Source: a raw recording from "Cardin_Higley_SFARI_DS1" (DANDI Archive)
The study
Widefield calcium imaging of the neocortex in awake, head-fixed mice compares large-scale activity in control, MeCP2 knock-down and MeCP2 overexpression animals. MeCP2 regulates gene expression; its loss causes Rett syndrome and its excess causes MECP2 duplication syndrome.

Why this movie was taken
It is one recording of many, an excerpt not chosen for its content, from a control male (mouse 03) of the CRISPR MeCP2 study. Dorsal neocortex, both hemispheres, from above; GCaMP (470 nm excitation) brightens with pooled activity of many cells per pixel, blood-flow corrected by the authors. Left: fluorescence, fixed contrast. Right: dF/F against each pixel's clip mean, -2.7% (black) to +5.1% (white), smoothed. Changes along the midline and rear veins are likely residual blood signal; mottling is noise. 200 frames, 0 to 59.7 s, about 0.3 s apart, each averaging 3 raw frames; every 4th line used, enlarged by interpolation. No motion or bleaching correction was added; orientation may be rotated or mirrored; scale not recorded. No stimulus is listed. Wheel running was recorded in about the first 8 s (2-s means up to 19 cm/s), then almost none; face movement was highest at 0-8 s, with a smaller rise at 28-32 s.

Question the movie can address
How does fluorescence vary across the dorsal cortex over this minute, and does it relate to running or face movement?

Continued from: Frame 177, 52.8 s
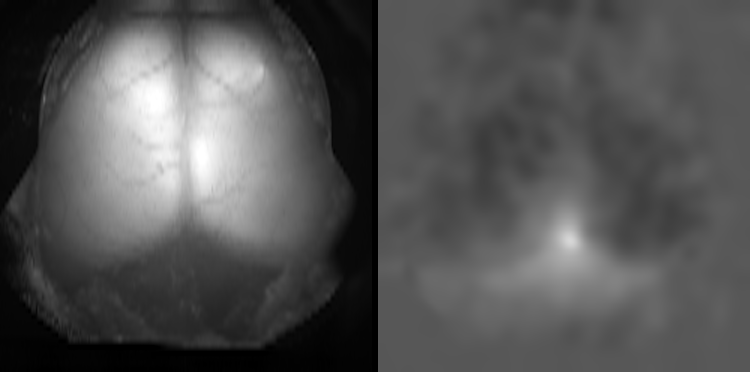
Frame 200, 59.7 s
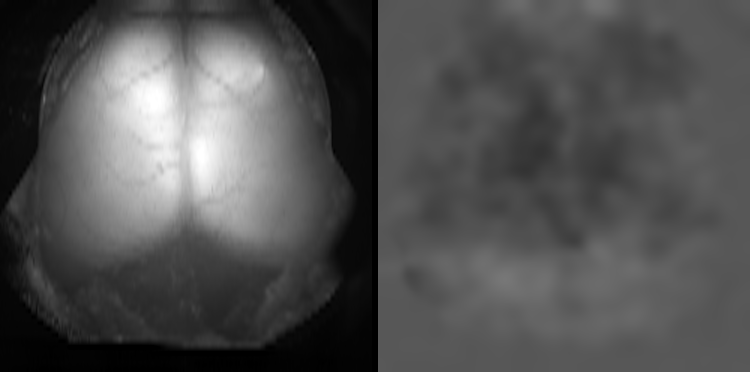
Cortical populations spend most of the last seven seconds in the low state, while frontal cortex repeatedly goes its own way. Central and posterior medial cortex are about 1-1.5% below the mean at 53.4-54.3 s. Paired anterolateral frontal areas, perhaps orofacial, then rise to about 1% above it at 54.6-54.9 s and again at 55.8 s, the clearest frontal-central split of the clip, with no medial surge following directly. The frontal pair then fades, and the deepest trough, near 2% below at 56.7 s, lies beside the posterior midline, probably in retrosplenial cortex. A local withdrawal of thalamic or cortical drive could cause this, but the nearby veins make residual blood signal a rival.

A broad rise to about 1% at 58.2-58.5 s, stronger in one frontal hemisphere, reverses by 59.1 s, when medial cortex falls about 1.5% below the mean as the venous junction darkens sharply; most cortex is slightly low by 59.7 s. Mean face movement rises again over the last 2 s, without running. Tissue behind the cortex brightens too, so blood signal probably contributes.

Across the minute, the most sustained activation accompanied face movement and then running, a strong posterior burst fell within the later face-movement rise, and small pulses fell within weaker ones. Other brief surges had no clear behavioural partner, so coupling is only partial, and one clip cannot measure it.

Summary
Neurons across dorsal cortex admit calcium when they fire, and GCaMP pools this over cell bodies, dendrites and axons; callosal, thalamic and neuromodulatory inputs probably keep the hemispheres in step. With face movement already high but the wheel barely turning (mean 1 cm/s over 0-2 s), this control mouse's cortex moved from near its mean (0.0 s) to a broad surge peaking at 1.5 s. During running, paired central territories, probably limb sensorimotor cortex, stayed active until a collapse at 7.2-7.5 s and a deep trough at 8.4 s. Afterwards cortical populations mostly held a low, fluctuating state, about 1-2% below the mean in much of cortex up to 23 s. Brief activations interrupted it at 9.6 s, 13.2 s, 18.0 s, 24.6-25.5 s, 28.5-31.2 s, 40.2 s, 43.2-43.8 s, 47.4 s, 50.1 s, 51.9 s and 58.2-58.5 s. The strongest, at 29.1-29.7 s, peaked in posterior, probably visual, cortex during the smaller face-movement rise, then passed to frontal cortex (30.9 s). Anterolateral frontal areas often departed from central cortex, most clearly at 54.6-55.8 s. Signals along the midline and rear veins probably reflect blood and often step together with cortex, so abrupt steps such as 47.4-47.7 s may be partly blood; no sideways brain movement was measurable.

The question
Partly. Cortical fluorescence varied from about 2% below the clip mean (lower medially at 8.4 s) to about 5% above it, mostly bilaterally, with shifting regional patterns. The longest elevation (0.9-7.0 s) coincided with high face movement, began before most recorded running, was strongest in central cortex during running, and ended as running stopped. The 28.5-31.2 s activation coincided with face movement almost without running and was strongest posteriorly. The 40.2, 43.5 and 58.5 s events fell within weaker face-movement rises; the 24.6, 47.4 and 51.9 s events had no clear one, and cortex was near its mean at 0.0 s although face movement was already high. Over 2-s means, cortex followed face movement (r = 0.79) and running (r = 0.69), but the first 8 s and 28-32 s dominate: without them the face link is weak (r = 0.17). Two other control recordings agree: another mouse's cortex peaked as running was only starting, and this mouse, in a separate clip without running, showed a similar paired central surge with face movement. The link is therefore plausible but partial; 2-s means cannot order events, and there is one running bout.

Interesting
First, anterolateral frontal cortex sometimes rises before medial cortex (clearly at 24.0-24.6 s, less so at 46.5-47.4 and 51.6-51.9 s). This could be a travelling or staggered thalamocortical sequence, but at 28.2 and 50.1 s central cortex rose first, and after running the frontal and medial signals correlate best at zero lag. Confidence in a recurring frontal lead is low; faster imaging, lag analysis across many events and frontal silencing could test it.

Second, posterior cortex of one hemisphere exceeds its partner at 0.9-1.8 s, 3.6-4.2 s and 29.1-29.7 s, in a more lateral place at 1.2-1.8 s than later. Lateralised visual or somatosensory input or eye movement could cause this, as could uneven expression or optics, though the 40-52 s pulses are nearly symmetrical. The asymmetry is fairly clear, its cause uncertain; retinotopic mapping, eye tracking and recordings in darkness would help.

Third, the venous junction swings both ways during the first 8 s, stays darkest after running (averaging about 2% below its mean over 8-28 s), and is brighter from 36.0 s into the 50s, even when cortex is low (48.0 s). Its frame-to-frame steps also follow medial cortex (r about 0.7). A slow change in venous blood volume plus imperfect correction could produce this; large midline veins in other mice lose haemoglobin early in locomotion [PMC11931294], and blood changes alone can mimic activity [PMC12119086]. Confidence is moderate that it is vascular, low for the cause; reflectance imaging, pupil tracking and a calcium-insensitive fluorophore could separate these.

